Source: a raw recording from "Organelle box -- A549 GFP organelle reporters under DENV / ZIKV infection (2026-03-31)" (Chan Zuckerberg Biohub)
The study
Live human lung adenocarcinoma cells (A549), each well carrying one GFP-tagged organelle marker, were imaged in 3D every 6 h on a spinning-disk confocal, either uninfected (two wells) or after adding dengue or Zika virus. The collection lets organelles be compared across conditions.

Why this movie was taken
It is one of nine Zika fields (well D2) for the TOMM20 marker; uninfected (A2, B2) and dengue (C2) fields share its layout and fixed contrast. It was not chosen for what it shows and may be uneventful. Left: GFP-TOMM20 (mitochondrial outer membrane), maximum projection that may not span the full cell depth, gamma 0.7, brightest parts may saturate. Right: label-free phase of the same field, one plane. Four frames, at 0, 6, 12 and 18 h after the first; filming began a few hours after virus was added, dose not given. 0.352 µm per pixel. No channel reports which cells are infected. Cells can move, divide or detach unseen between frames. Bleaching, drift and focus are uncorrected. Fields of one well may overlap and are not independent replicates.

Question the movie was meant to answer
Do the amount, shape or distribution of mitochondria, or the cells themselves, change over 18 h in a Zika-exposed well, and would any change differ from that in uninfected wells?

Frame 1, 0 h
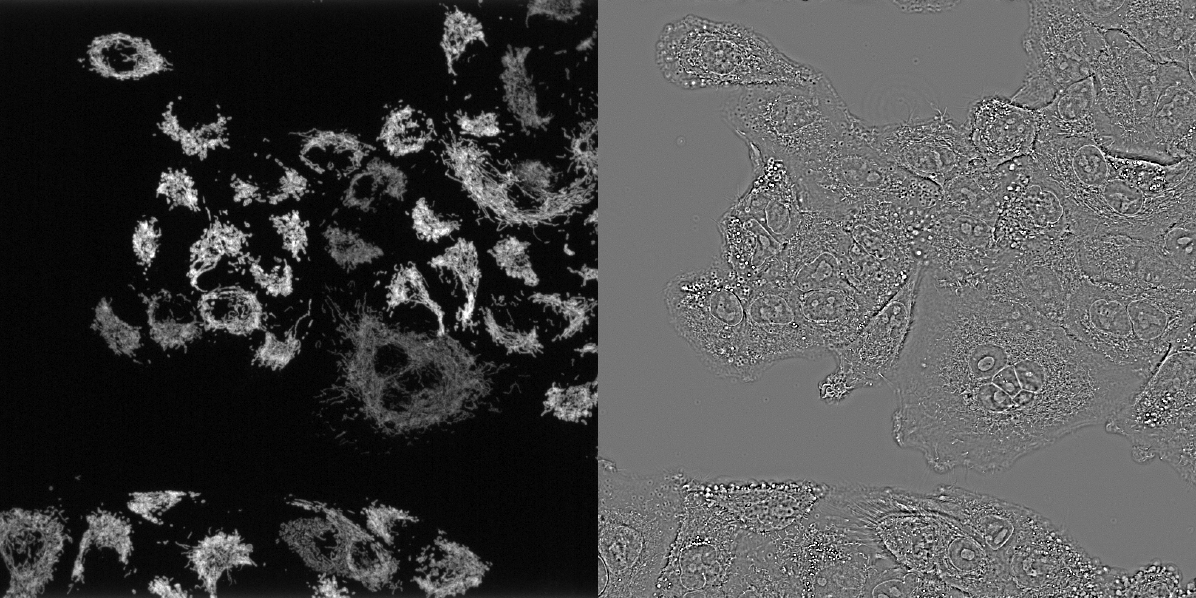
These A549 cells are lung epithelial cells that grow as flat, adherent islands. GFP-TOMM20, a subunit of the import receptor on the mitochondrial outer membrane, outlines their mitochondria, which fuse, divide and travel along microtubules to suit supply and demand. Zika replicates on remodelled ER, which contacts mitochondria; in other work it fragmented the network in neural stem and glioblastoma cells, while elongation was reported in Huh7 liver cells (PMC7785723). The experiment asks whether that balance, or the cells' survival, shifts here.

At this point the population looks healthy: cells are spread and joined in sheets with open margins, and their nuclei and nucleoli are clear in phase. The exception is a small blebbed body with no clear TOMM20 signal at the island's free edge, possibly the remnant of a dying cell. A few cells are already packed with vesicles. Mitochondria already differ between neighbours. Many cells hold short, densely packed mitochondria as a ring or a cap on one side of the nucleus, leaving the thin periphery sparse, while others extend long tubules. A giant cell with several nuclei, probably from failed cytokinesis or fusion, spreads fine filaments outward; its dim signal may mean less reporter per mitochondrion, not fewer mitochondria.

Virus has been present for a few hours, and no marker identifies infected cells, so short mitochondria cannot be attributed to Zika. This variety is the baseline for later frames.

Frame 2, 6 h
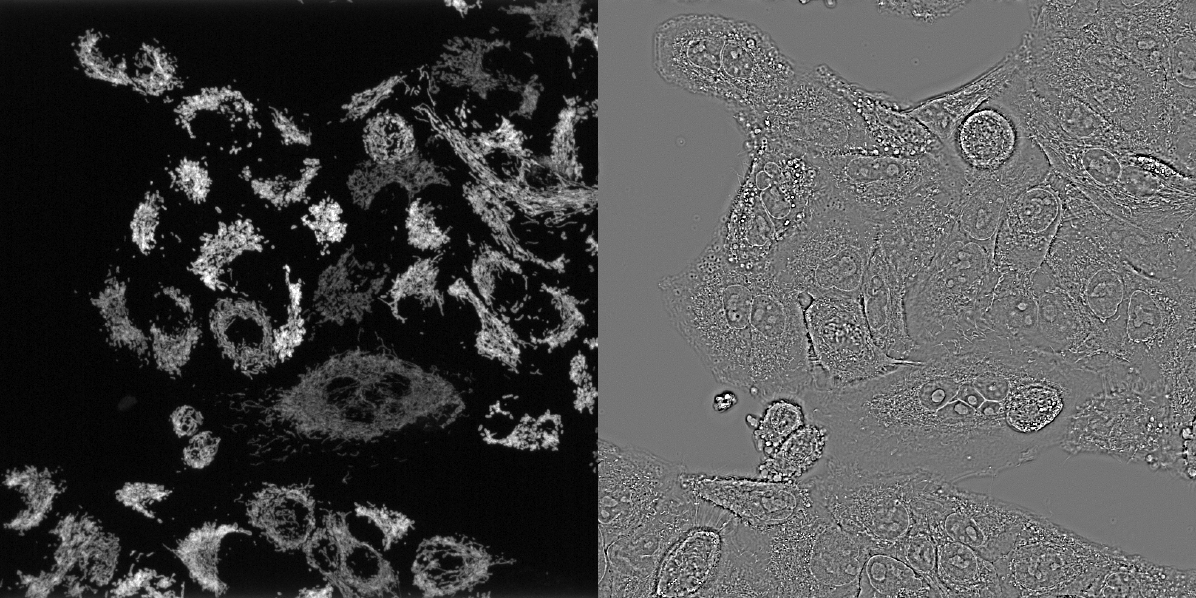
Over these six hours the population keeps migrating and appears to be dividing rather than collapsing. The elongated cell at the island's tip, which had one nucleus and one mitochondrial ring, now holds two nuclei and two mitochondrial masses, so it has become two daughters or, if cytokinesis failed, one binucleate cell. Another cell has rounded up into a sphere about 19 µm across, with short mitochondria spread throughout it, as expected in mitosis, when microtubules reorganise and Drp1-driven fission helps share mitochondria between daughters. A third, near the giant cell, has pulled in its edges; the nuclear outline and nucleoli it showed at 0 h have given way to coarse clumps inside a ring of mitochondria, probably condensing chromosomes in early mitosis. Two small, adjoining round cells in the gap may be new daughters, although their blebbed outlines and a shrunken body nearby leave cell death possible.

The giant cell has drawn its mitochondria into a spindle-shaped mass around its nuclei while its thin margin reaches the neighbouring island, partly closing the gap. A rounded body overlies or lies within it, without a bright TOMM20 outline.

Spread cells still mix short, clumped mitochondria with long tubules, some now drawn into long parallel bundles, and the number of free mitochondrial ends per unit length is unchanged, so no network-wide shift has appeared. Neither rounding nor fragmentation can be assigned to Zika without an infection marker.

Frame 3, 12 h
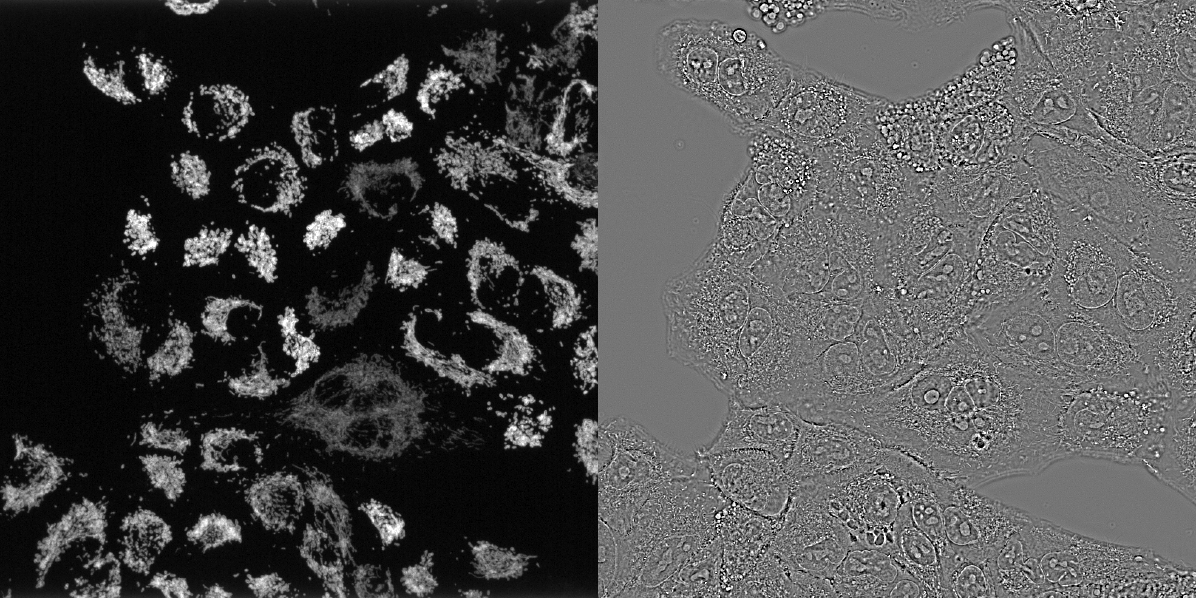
The population is still proliferating and spreading. Where the two small round cells sat in the gap, flat cells with compact mitochondrial masses now bridge the islands, favouring new daughters over dying cells, although migration could also fill the space. The rounded, probably mitotic cell is gone, and two adjacent TOMM20 clumps lie near its place. The cell near the giant cell, whose chromosomes appeared to be condensing inside a complete mitochondrial ring, has been replaced by two smaller crescents beside paired nuclei, as expected if each daughter inherits about half the network.

The network is becoming more broken up. In the upper part of the island, the long, parallel mitochondria have given way to shorter, looser ones, and across the field free mitochondrial ends per unit length are up about 12% on the previous frame, while other cells keep elongated bundles. That could reflect fission, or cells rounding or moving; two uninfected fields rise by about 8 and 12% over the same interval, and a third hardly at all, so it is not specific to virus.

The giant cell's mitochondria have drawn from a 70 µm spindle into a shorter, rounder mass, with sparse filaments still reaching outward. The round body over it has disappeared; a small cluster of dark inclusions now lies beside its nuclei. Vesicle-packed cells line the upper margin, and a cell in the lower island is edged by dark, vacuole-like spaces. Zika causes vacuoles in neural progenitors (PMC7697661), but granular cells were present earlier, so the cause remains open.

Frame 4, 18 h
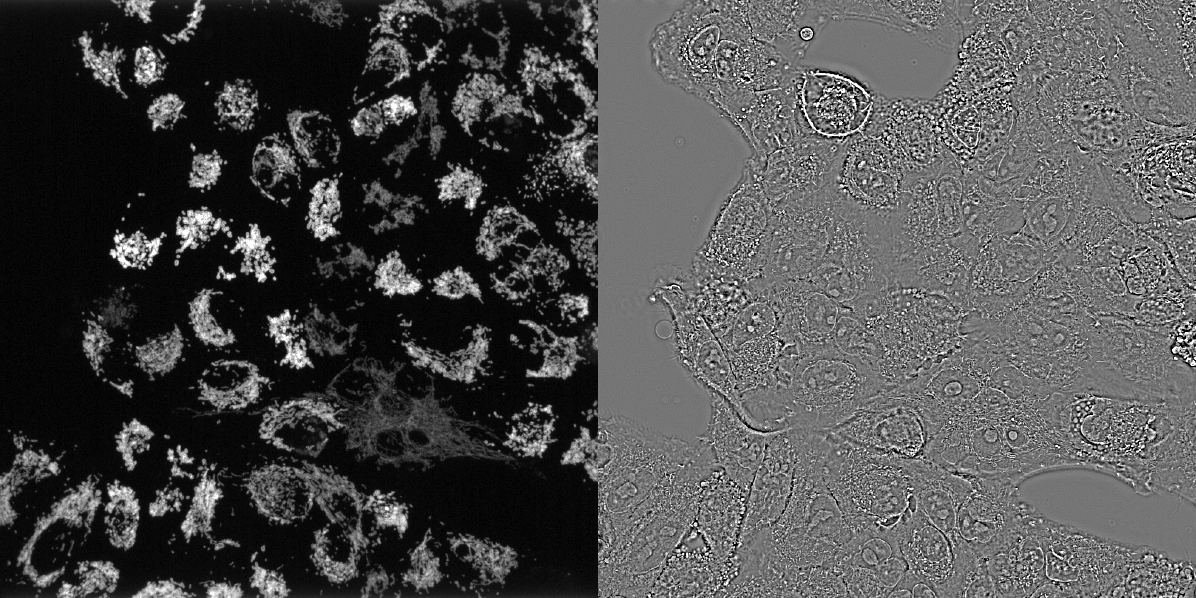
The population still covers more ground: no widespread death appears, and the island's upper gap narrows. Two dim crescents have been replaced by about four smaller dim masses, as expected if weakly expressing cells divided and shared their TOMM20 between daughters, although migration could contribute. Near the upper margin a cell has contracted inside a taut, angular rim, its short mitochondria gathered in the central 16 µm or so; it could be entering mitosis or simply losing adhesion. At the left margin a broad, thin lamella has been replaced by a thick, taut edge, suggesting local tension rather than wholesale withdrawal.

Several cells now hold shorter, more separate mitochondria: the arc-shaped bundle has loosened into rods, and a cell toward the right side scatters isolated dots where long tubules lay. Free mitochondrial ends per unit length are now about 23% above the first frame, against 2 to 7% in three uninfected fields. Increased fission is plausible, but crowding, cell exchange or focus could contribute, and the giant cell keeps long filaments.

The giant cell's inclusions are no longer evident, but granular cells have become more common. The upper margin stays packed with vesicles, and several cells on the right side, in the lower island and inside the left margin now look coarse, vesicle-laden or shrunken; the one at the left margin has only dim TOMM20. This could be early cytopathic stress, lipid storage or cells piling above the sheet, and no marker says which of them are infected.

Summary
A549 cells balance mitochondrial fusion, fission and microtubule transport while migrating and dividing as adherent sheets. At 0 h, most cells packed short mitochondria around or beside the nucleus, while others, including a dim multinucleated giant cell, extended long filaments. By 6 h, the single nucleus and mitochondrial ring at the island's tip had become two of each, another cell had rounded with its mitochondria distributed throughout, and a third seemed to be condensing its chromosomes inside a mitochondrial ring, all consistent with mitosis. By 12 h, paired TOMM20 clumps and crescents near those last two sites suggested daughters, and flat cells bridged the islands. By 18 h, the upper and lower gaps had narrowed further, one cell had contracted near the upper margin, and the left margin had become locally taut.

In the upper right of the island, long parallel mitochondria present at 0 and 6 h gave way to shorter, looser ones at 12 h and compact or scattered ones at 18 h. The giant cell kept fine filaments throughout. No widespread death was visible, but coarse, vesicle-laden or shrunken cells became more common between 12 and 18 h.

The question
This movie answers the question partly. The sheet grew from about 69% to 86% of the field, with division likely at 6 h and no mass loss. TOMM20 signal rose in step, so signal per covered area stayed constant within about 2%: there is no evidence for more or less mitochondrial marker. Shape did change: free mitochondrial ends per unit length rose about 23% by 18 h, mostly after 6 h. Fission could explain this, as could division, crowding, cell exchange or focus. Short mitochondria were already common at 0 h, and no collapse of the network occurred.

The comparison with uninfected wells is suggestive. The same measure rose 15 and 24% in two other fields of this Zika well but 2 to 7% in three fields from the two uninfected wells (2 to 13% with other thresholds). Coarse granular texture also rose in all three Zika fields between 12 and 18 h, to about 5 to 8% of the cell area, against 1 to 3% in the uninfected fields at 18 h, although it was already 4 to 7% in the Zika fields at 0 h. These are one Zika well and a few fields that are not independent, and the Zika fields were more crowded at 18 h (81 to 86% covered against 67 to 74%), so virus cannot be separated from density or well. Survival does not rule infection out: wild-type A549 sheets given a low dose of Zika kept their confluence for six days (PMC7349056). Density-matched replicate wells, length measurements in tracked cells and an infection marker would decide.

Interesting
1. A rounded body lay over or within the giant cell at 6 h, and a small cluster of dark inclusions lay beside its nuclei at 12 h but was no longer evident at 18 h. The giant cell may have engulfed and digested a neighbour; a cell merely passing over it is equally possible. Confidence is low. Membrane and LAMP1 labels with imaging every few minutes in 3D would test this.

2. Dim-TOMM20 cells sit near one another, and about two dim masses became four by 18 h. Reporter level may be inherited within a clone. Confidence is moderate for persistent dimness and low for lineage. Dense tracking, plus antibody staining for total TOMM20, would separate reporter expression from mitochondrial content.

3. Coarse vesicles crowded cells at the upper free margin at 12 and 18 h, and granular or shrunken cells appeared elsewhere by 18 h. Vesicles could be lipid droplets, stress vacuoles or, less likely, lamellar bodies, which in A549 cells were seen after about three weeks of culture but not at 11 days (PMC5085087). Confidence is moderate for the increase and low for identity or a viral cause. BODIPY, LysoTracker, a death dye and viral envelope staining, compared with uninfected sheets of equal density, would distinguish them.

